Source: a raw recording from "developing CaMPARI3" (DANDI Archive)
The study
CaMPARI is a calcium sensor that violet light converts permanently from green to red while calcium is high. It also dims reversibly when it binds calcium, the opposite sign to GCaMP. To develop CaMPARI3, the authors expressed CaMPARI1 and candidate variants in mice with viral vectors and compared them by two-photon imaging of living visual cortex.

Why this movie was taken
It is one of many recordings comparing variants, here variant 15, delivered by retro-orbital PHP.N-capsid virus (mouse phpV15-4, P60). It was recorded during visual stimulation, type and timing not stored, at 950 nm, 70 µm deep by its name. Left: fluorescence; active neurons should darken. Right: same area, fall below each pixel's 85th percentile in this clip, in noise units (1 black, 10 white); a calcium rise should look white. Noise mottle, tissue movement, bleaching, stray light or vessel shadows can also show there. The clip is 59.6 s, 150 frames, 0.4 s apart, each averaging 12 raw frames, smoothed in time and space. It is a 172 x 172 px crop of a 512 x 512 field, chosen with the authors' traces, so not a random sample. Motion and bleaching are uncorrected; scale not recorded; orientation uncertain.

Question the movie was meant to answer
Does the sensor's fluorescence change during visual stimulation, and if so where, when and by how much?

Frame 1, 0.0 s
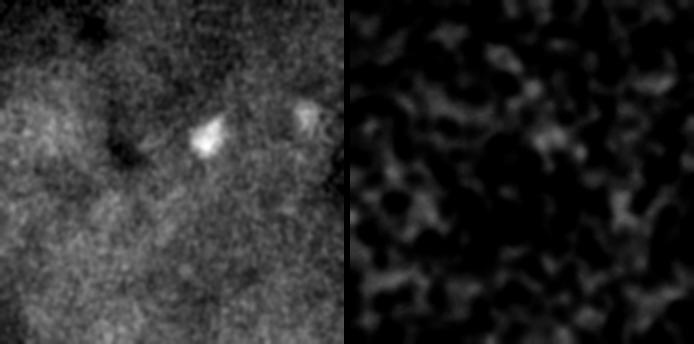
The tissue is superficial visual cortex in a living mouse. At 70 µm, near the border of layers 1 and 2, sparse cell bodies sit among axons and dendrites, including the apical tufts of deeper neurons. A systemically delivered virus has made some of these cells produce CaMPARI variant 15. When a neuron fires, voltage-gated channels admit calcium, and the sensor binds it and dims. As pumps and exchangers clear the calcium, the sensor should brighten again, typically over seconds. Visual stimulation should drive synaptic input and spiking in responsive cells, so this recording tests whether that darkens them, and by how much.

One compact, strongly fluorescent body, probably a soma, stands out, with a dimmer one further along. Bright resting signal fits high expression, low calcium or both. The diffuse glow around them probably comes from sensor in fine processes too small to resolve, and the dark gaps may be blood vessels or unlabelled cells.

No cell is convincingly active yet, but the bright soma is not at rest either: it sits about 6% below its own high baseline, the most distinct fall in the field, against about 2% for the tissue. It could be part-way through an earlier calcium rise, though one frame cannot show that. Elsewhere the fall is weak and scattered, consistent with low calcium.

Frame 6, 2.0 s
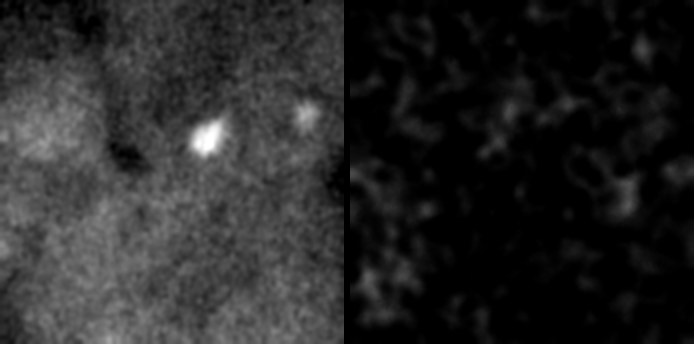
The bright cell moves closer to its own high baseline, as sensor losing calcium would. It gains about 6% of its fluorescence between 0.0 and 2.0 s, smoothly, while the surrounding tissue gains less than 1%, and its fall is nearly gone by 2.0 s. If this is calcium, the cell is finishing an earlier rise, with pumps and exchangers clearing it and the sensor shedding its bound calcium. That remains a guess, because the start of that rise is not in the clip. The change is too confined to the soma to be a shift in stray light or in light absorption by blood, but a slight change of focal plane through the cell could still account for it.

The dimmer body stays nearly steady, and neither cell shows a new darkening. A faint patch of fall persists in the process-rich tissue below and between the two bodies. It could be modest calcium in fine axons or dendrites, but has no matching cell body and is no proof of a visual response.

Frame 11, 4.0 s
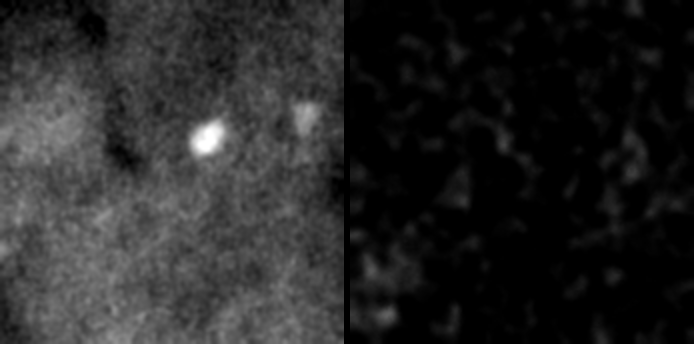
Both labelled cells stay in a low-calcium, quiet state. The bright soma holds its fluorescence and shows almost no fall from its own high baseline, so nothing suggests a burst of spikes large enough for this variant to report. It did not dim again after the small recovery noted earlier, which neither confirms nor rules out a calcium cause.

The weak fall in the process-rich tissue between and below the two bodies fades gradually after 2.4 s, breaking into fragments no stronger than the mottle. Calcium clearance from fine axons or dendrites could do this, but scattered patches elsewhere fade too, which favours noise or another shared cause.

Sideways drift is very small: the tissue stays in register to less than half a recorded pixel, and the bright soma keeps its size and elongation. The dimmer body gains a faint extension below, perhaps a proximal process catching the focal plane, so a slight change of depth cannot be excluded. No visual response is evident yet.

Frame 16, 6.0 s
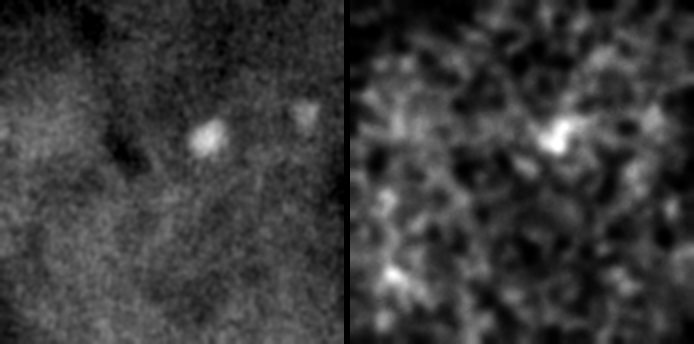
The labelled tissue dims together for the first time, as it would if visual drive raised calcium in many axons, dendrites and cell bodies at once. From about 4.4 s the process-rich tissue loses some 5% of its displayed brightness, bottoming at 5.6 s, and the bright soma loses about 14% by 6.0 s. The dimmer body loses about 7%. A soma-sized patch below the dark gap is ahead of them: it is down by about 10% at 4.8-5.2 s, twice as much as the tissue around it, and is already recovering at 6.0 s.

If this is calcium, synaptic input and spiking are probably opening calcium channels faster than pumps can clear the ion, so more sensor is bound and dim. Because the patch and the soma lose more than the tissue, they are the best candidates so far for cellular responses, though unlabelled background light dilutes the tissue's percentage.

Brighter structures lose proportionally more light, so a drop in stray light, which would take the same amount everywhere, is not the main cause. Blood-vessel absorption would dim everything by a common fraction and stays open. Sideways movement is negligible; a change of depth cannot be excluded. Recovery will help to separate these.

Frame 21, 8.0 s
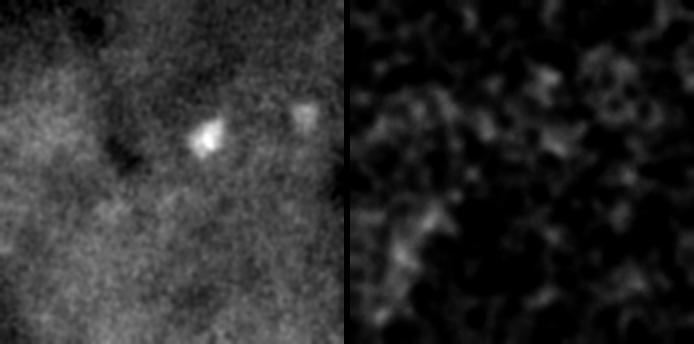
The labelled tissue regains fluorescence, as it would if pumps and exchangers cleared calcium and the sensor shed it. The dip that began near 4.4 s reverses, but only partly so far: the process-rich tissue has made good about half of its loss by 7.2 s and some 60% by 8.0 s. The bright soma lags, beginning to rise at 6.8 s and regaining about half of its loss by 8.0 s. The fall took little more than a second and a half, while recovery takes longer, the asymmetry expected of a calcium rise read by a sensor that lets go of calcium slowly.

The soma's lag is modest but survives when each structure is compared with its own baseline, so it is not just brightness keeping a small deficit above noise. Slower clearance from a cell body than from thin processes could explain it.

This reversal argues against bleaching or permanent photoconversion as the main cause, and fits calcium, focus or blood-absorption changes. A weak oblique band of fall persists in the tissue below the dark gap, perhaps in processes or at a shifting vessel edge. Without stimulus timing, a visual response remains unproven.

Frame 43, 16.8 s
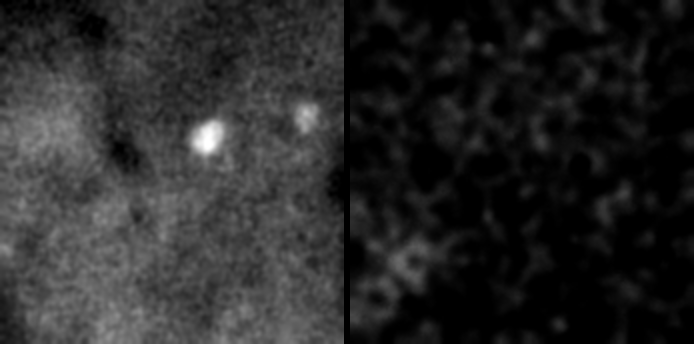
The labelled tissue goes through a second shared dip and recovers. In between, the bright soma returned only to within a few per cent of its earlier high level, with a small fall of its own near 9.2 s. From 12.4 s the soma and process-rich tissue fall together, reaching their minimum at 13.6 s, exactly 8.0 s after the tissue's first minimum. The soma loses about 7% and the tissue about 4%, roughly half the soma's earlier dip. Both are half recovered by 15.2-15.6 s and nearly back by 16.8 s.

A repeated stimulus could do this by driving calcium into many processes and the soma, with clearance in between; 4 s of drifting grating followed by 4 s of grey has been used with CaMPARI1 in this area (PMC9871923). Two dips 8 s apart would also suit slow vessel-diameter oscillations, known in cortex near 0.1 Hz. This time the soma's loss is what its brightness predicts, so nothing here is peculiar to that cell.

A separate patch of fall, at the tissue margin well below the dark gap, waxes and wanes but outlasts the dip, so it probably has a local cause, such as slow drift. The dimmer body dims only as much as the tissue around it.

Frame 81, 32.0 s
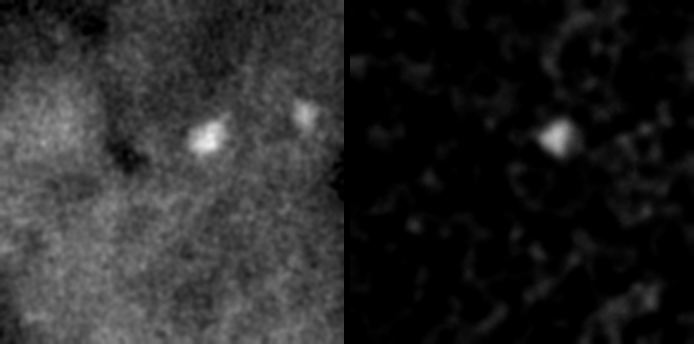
The bright soma goes into its longest and deepest low, as sustained firing would produce by holding calcium high. At full brightness until about 20.8 s, it loses some 15% by 22.0 s, starting with a third shared dip in which the tissue loses about 4% and bottoms at 21.6 s. The tissue is half recovered by 24.0 s; the soma eases slightly near 24.4 s, sinks again by 26.0 s and stays low to 30 s, beginning to rise by 32.0 s. A weaker shared dip at 29.6 s is again 8.0 s after the last. The soma's size and position hardly change through the low and the tissue beside it is near baseline, so its fall is local; a shift in depth is the main remaining rival.

The soma-sized patch below the dark gap, probably a dimly labelled neuron, gives the clearest separate event. It starts to dim at about 25.6 s, is lowest at 27.6 s with a loss near 14%, against about 2% around it, and is back by about 31 s. This fits a burst of spikes: calcium enters through voltage-gated channels and the sensor dims, then recovers over seconds as pumps and exchangers clear the ion. A local vessel or tissue shift remains possible. The event falls between two shared dips, so it does not follow their rhythm.

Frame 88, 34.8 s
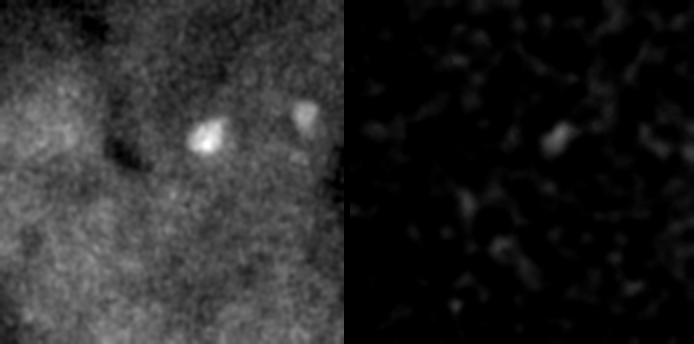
The bright soma regains much of its lost fluorescence, as it would if sustained firing stopped and pumps and exchangers cleared the calcium, freeing the sensor. Its rise, already under way at 32.0 s, speeds up after 32.4 s and peaks at 34.0 s, making good about 60% of the remaining deficit in two seconds. It is a gradual climb, slower than the cell's abrupt fall about 21-22 s into the clip, which is how a calcium signal read by a slowly unbinding sensor should look.

This reversal weakens bleaching or photoconversion as an explanation, neither of which would undo itself so quickly. Focus remains a rival: the dimmer body also becomes rounder and a few per cent brighter by 33.6 s, although the soma itself does not enlarge as it brightens.

A modest fall reappears over the soma at 34.8 s, while the surrounding process-rich tissue stays near baseline, so this small change belongs to the cell rather than to the field. It is too briefly seen to call a new response. The probable neuron below the dark gap is back at full brightness and shows no repeat of its dimming.

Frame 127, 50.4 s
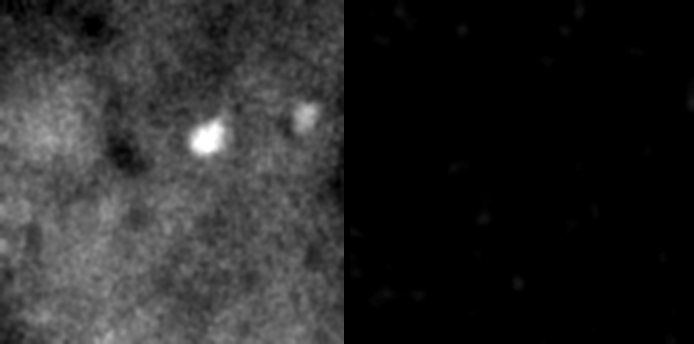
The bright soma goes through one further clear dip and then settles into its highest-fluorescence state, as expected if it fires little, calcium stays low and most sensor is unbound. A small fall of its own, near 35.5 s while the tissue stays at baseline, is followed by a shared dip. The tissue loses about 3%, bottoming at 37.6 s, and recovers as the soma goes on falling to about 7% at 39 s; the soma is back by 42 s. That delay suggests calcium in the cell outlasting the shared event. The dimmer body has a brief, weak fall of its own near 40.8 s.

A weaker shared dip bottoms at 45.6-46.0 s, again 8 s later. The tissue loses about 3% and the soma about 5%, no more than its brightness predicts, so this one needs no separate response of the cell. It has faded by 47.6-48.4 s. At 50.4 s the soma is brighter than at 34.8 s, with no fall left, so bleaching or photoconversion has not dominated its signal.

The probable neuron below the dark gap dims alone by about 8% at 43.2 s, on the same spot as its strong event near 27.6 s, and is largely recovered by 44.8 s. Repetition at one soma-sized spot favours a cell over a chance shift of the gap's edge.

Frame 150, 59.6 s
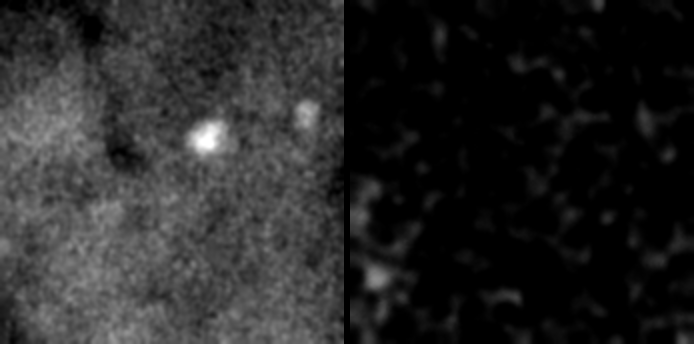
The bright soma dims again and recovers, as it would if a burst of firing let calcium in and pumps and exchangers then cleared it. The probable neuron below the dark gap leads, already falling at 51.6-52.0 s and losing about 11%, twice as much as the tissue around it. By 53.6 s the process-rich tissue has lost about 5%, and by 54.0 s the soma about 16%. The tissue is half recovered by about 55.6 s, the soma only by about 57 s, and the soma is back at its usual baseline by 58.0 s.

The lag repeats that of the first dip. Scaled for the tissue's own dimming, the soma is still about 11% low at 54-56 s, so the cell adds a contribution of its own that brightness alone cannot produce; a change of depth is the remaining rival.

This dip follows the one near 46 s by 8.0 s, as the shared dips have done throughout. So strict a rhythm suits a clocked stimulus better than vessels oscillating freely, whose timing wanders. Vessels dilating in response to each stimulus could still dim the whole field: in mouse visual cortex, GFP that cannot sense calcium also dims during gratings (PMC12119086). At 59.6 s the soma dips slightly and a local fall appears at the tissue margin, both too new to interpret.

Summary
CaMPARI variant 15 dims when firing lets calcium in, and brightens as pumps and exchangers clear it. One bright soma in superficial visual cortex was close to baseline at 2-4 s. The whole labelled field then dimmed every 8.0 s, with minima at 5.6, 13.6, 21.6, 29.6, 37.6, 45.6 and 53.6 s. The soma joined each dip but differed between them: about 14% at 6 s, 7% at 14 s, 15% at 22 s, 7% at 39 s, 5% at 46 s and 16% at 54 s. After the 21.6 s dip the tissue recovered while the soma stayed low for about 10 s, then climbed back over two to three seconds. A soma-sized patch below the dark gap, probably a dimly labelled neuron, dimmed alone at about 26-31 s (14% at 27.6 s) and weakly at 43.2 s, and led the shared dips near 5 and 53 s. The field ended no dimmer than it began and the soma repeatedly regained full brightness, so neither bleaching nor permanent photoconversion dominated. Sideways movement stayed below half a recorded pixel; a change of depth could not be measured.

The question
Largely yes for change, where and when; probably, but not certainly, for a visual cause. Fluorescence changes repeatedly and reversibly. The soma falls by up to 14-16% of displayed brightness, the probable neuron by about 14%, and the process-rich tissue by 3-5%. These include the detector's offset, so the true fractions are larger. Timed from the start of each recording, the 8.0 s rhythm has similar phase in all six recordings compared, five mice and three variants, though it is weak in some. Each dip starts about 4 s into the cycle. Vessels oscillating freely would not align like this, but a stimulus started with the recording would, and 4 s of grating with 4 s of grey has been used with CaMPARI1 (PMC9871923). The dips scale with brightness, which argues against stray light. Stimulus-driven vessel dilation remains possible, since GFP that cannot sense calcium also dims during gratings in this area (PMC12119086). The 4.0, 20.0 and 50.4 s frames show the recovered soma; 6.0, 22.0 and 54.0 s show it dimmed.

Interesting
1. Shared dimming recurs every 8.0 s and keeps phase with recordings from other mice. I am confident of the rhythm, fairly confident that it follows the stimulus, and unsure how much is calcium and how much is blood. Align it to stimulus times, repeat in darkness, and image vessel diameter together with a calcium-insensitive fluorophore.

2. The soma's dips vary from cycle to cycle and can outlast the tissue's, most of all after 21.6 s. This survives scaling for the tissue's own dimming, and the cell's size and position barely change. Direction-tuned or sustained firing could do this, but so could a shift in depth. Confidence in a calcium cause is moderate. Test with known grating directions, volumetric imaging and cell-attached recording.

3. The patch below the dark gap dims at least four times on the same soma-sized spot, twice leading the field and twice out of step with it. A dimly labelled neuron with its own firing pattern fits best; a vessel edge is less likely. Confidence is moderate. Test with a vessel dye, a soma marker and repeated trials.

